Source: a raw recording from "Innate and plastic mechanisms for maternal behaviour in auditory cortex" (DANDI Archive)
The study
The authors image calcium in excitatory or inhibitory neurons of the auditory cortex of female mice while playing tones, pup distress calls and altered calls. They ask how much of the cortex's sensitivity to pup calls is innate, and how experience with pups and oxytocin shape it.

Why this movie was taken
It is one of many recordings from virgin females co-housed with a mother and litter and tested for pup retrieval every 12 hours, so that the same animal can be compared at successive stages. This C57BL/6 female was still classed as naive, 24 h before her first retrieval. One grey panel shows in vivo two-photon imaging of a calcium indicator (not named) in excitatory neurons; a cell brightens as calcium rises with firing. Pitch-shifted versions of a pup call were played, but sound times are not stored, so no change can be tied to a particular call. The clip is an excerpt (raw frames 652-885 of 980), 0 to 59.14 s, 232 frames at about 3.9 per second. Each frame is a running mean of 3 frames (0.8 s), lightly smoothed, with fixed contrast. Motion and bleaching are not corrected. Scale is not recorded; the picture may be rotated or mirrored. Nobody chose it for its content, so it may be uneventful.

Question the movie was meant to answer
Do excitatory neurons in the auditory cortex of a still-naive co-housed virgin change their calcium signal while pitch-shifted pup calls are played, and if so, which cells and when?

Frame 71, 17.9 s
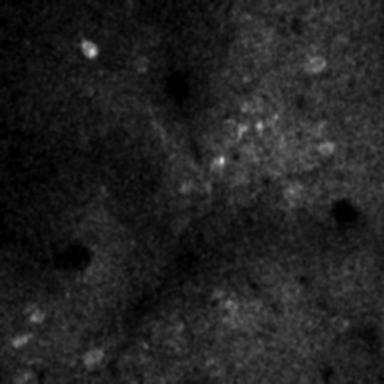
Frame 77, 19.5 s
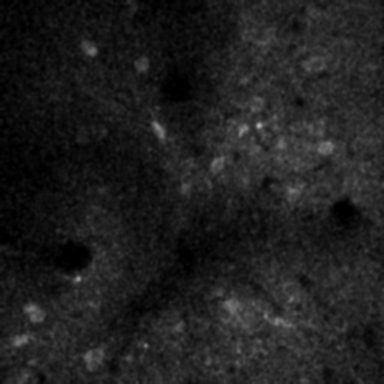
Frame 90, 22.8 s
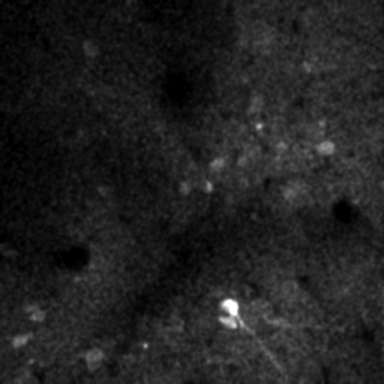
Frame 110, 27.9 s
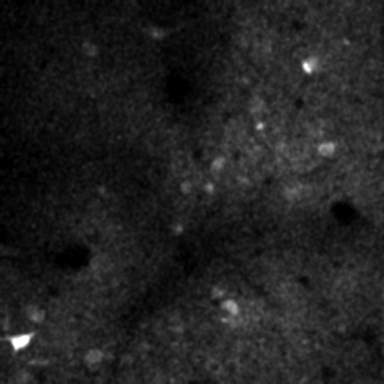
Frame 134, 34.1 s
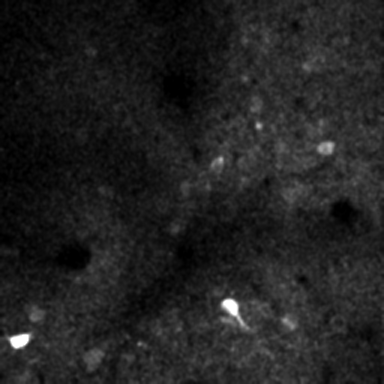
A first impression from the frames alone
The same scattered ensemble fires together about every ten seconds, with one partly substituted cast. Seen: the set brightens within about half a second near 18.4, 28.7 and 49.2 s, and a largely different set (a soma near the round vessel, dark-band somata, puncta) brightens near 39.2 s. The spacing is about 40 imaging frames. Established: spontaneous cortical ensembles can recur, but such regular spacing is typical of a timed stimulus. Inference: these cells may be driven by the pup-call variants, and the 39.2 s variant may recruit a different subset. If so, a naive female already has a reliable, call-variant-dependent ensemble.

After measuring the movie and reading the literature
Pup-call neurons keep time with a hidden schedule
In a virgin mouse not yet retrieving pups, the same five auditory-cortex cells lit up together on 9 of 11 turns of a fixed 10-second cycle and never as a group between turns; the cycle probably marks when altered pup calls were played, although the sound times themselves are missing.

Auditory-cortex neurons can answer a sound sparsely, and averages hide which cells answered which presentation. The direct test here, alignment to the sounds, cannot be run because no sound log exists. The question is therefore whether the timing of the flashes gives the sounds away.

The flashes are real. Four events stand above all others, survive registration and peak at raw frames 725, 766, 806 and 845. Two strong events share a cast, the one near 28 s is a weaker copy with a bright neighbour, and the one near 39 s uses almost entirely different cells. The first reader missed a silent slot about 7 s in: in this clip the five-cell core answers 3 of 5 slots.

Onsets fall just after multiples of 40 raw frames. The same absolute phase recurs in a second recording of this field (p=0.004) and in another naive mouse (p=0.013), so in 3 of 4 pitch-shift movies; the fourth misses (p=0.087), as do both tempo movies. A spontaneous rhythm would not keep that phase across recordings, and recording lengths of 40N+20 frames fit a 40-frame trial. Averaging three frames or cutting an excerpt cannot create it either.

Cells chosen from two events here were then tested in the second recording. At least four of the five answered on 6 of 6 slots, and as a group in none of 119 off-slot windows. Across both, the group answered 9 of 11 slots. In the same-field tempo clip it answered none, though other cells there were active. I infer playback every 10.24 s; a cue or movement locked to the trials is not excluded, and the tempo silence is unexplained.

The claim that a call version swaps the cast is not supported. The 39 s set was seen once, and no more than two of its five cells came on together elsewhere. Strength does vary: the largest core responses fall on every third slot (p=0.008 corrected for four cycle lengths, 0.045 without a shared order), and the session name lists three pitch shifts. But this was found after looking, weakens across mice (p=0.085), and in the second recording leans on one ring-like soma.

What is seen is a clock and a recurring group of five cells in one naive female. Sound as the cause is inferred; dependence on call version is untested. The record's abstract already describes naive call-evoked excitation (the paper itself would not open), and reproducible local states to sounds are known (PMC4697675). This is a new case of a known kind. Folding all 980 raw frames at 40, then by every third slot, would decide the rest.

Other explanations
Spontaneous recurring ensemble or slow rhythm: about 2%; would not hold one absolute frame phase across recordings and mice, and the core never fires off-slot. 
Motion, focus or display artefact: about 1%; sub-pixel shifts, cell-specific rise and decay, events survive registration. 
Another time-locked cue (equipment noise at trial starts), or movement or arousal following sound, as the sole cause: about 5%. The tempo clips share the 40N+20 length and show no lock, which argues against equipment noise, but their trial clock is unverified and no movement record exists. 
Differing slots: (a) graded by call version, about 50%; (b) trial variability or brain state, about 50%. 
The 39 s cast: one chance or variable event about 70%; a true alternative ensemble for one version about 30%. It is slot-locked (onset z 2.8) but seen once; slots 14 and 17 of rec_15981032, same class if order is cyclic by three, recruit the core instead (mean 10.6 and 6.7 against 0.4 and 0.1 for the substitute cells; the base call may differ).

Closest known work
PMC4697675 (opened; nearest opened): local mouse auditory cortex activity to brief sounds falls into a few discrete states that group sets of stimuli. Same: a reproducible cast. Differs: abstract with a model, no pup calls, no naive female. Left as new: one counted example, five cells in one naive female, on a trial clock recovered without a sound log. 
PMC7677212 (source, not openable; abstract in the record only): same data and naive call-evoked excitation; the abstract concerns tempo, not single-trial casts to pitch shifts. 
PMC5830453 (passages): USV-responsive neurons in naive mice and mothers by genetic tagging and targeted recording; not simultaneous ensembles. 
PMC11538960 (passages): two-photon USV responses and responsive clusters; anaesthetised young mice, male USVs. 
PMC13321355 (passages): maternal experience and pup-call responses brain-wide; no such ensemble in passages read. 
PMC2214813 (not opened): sparse sound responses in awake auditory cortex.

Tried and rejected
Motion: rejected. Spontaneous rhythm: rejected by cross-recording phase lock. Search for the 39 s cast elsewhere: at most 2 of 5 cells together; one weak off-phase pattern match in the tempo clip, r=0.43. Cycles of 2, 4 or 5 slots: no support. Modulo-3 in other mice: in NV115 slots 20 and 23 are the only clearly correlated pair (r=0.43); in NV50 lag 3 gives 0.52 but lag 4 gives 0.49; off-slot peaks are as large as or larger than slot peaks in both. Blindness of the tempo clip: rejected, 21 ROIs there exceed 8 noise units (largest 17.8) while core cells reach only 2.0-3.3. Firing sequence within an event: differences of 1-2 smoothed frames, below resolution. A failed registration call (12) was replaced by a direct shift search (15). 
Processing: the 3-frame mean blurs onset by about one frame and smoothing can merge neighbours, but neither can create a 40-frame period, or repeat it at the same raw phase in clips cut at unrelated frames. The excerpts do limit counts to 5-6 slots each.

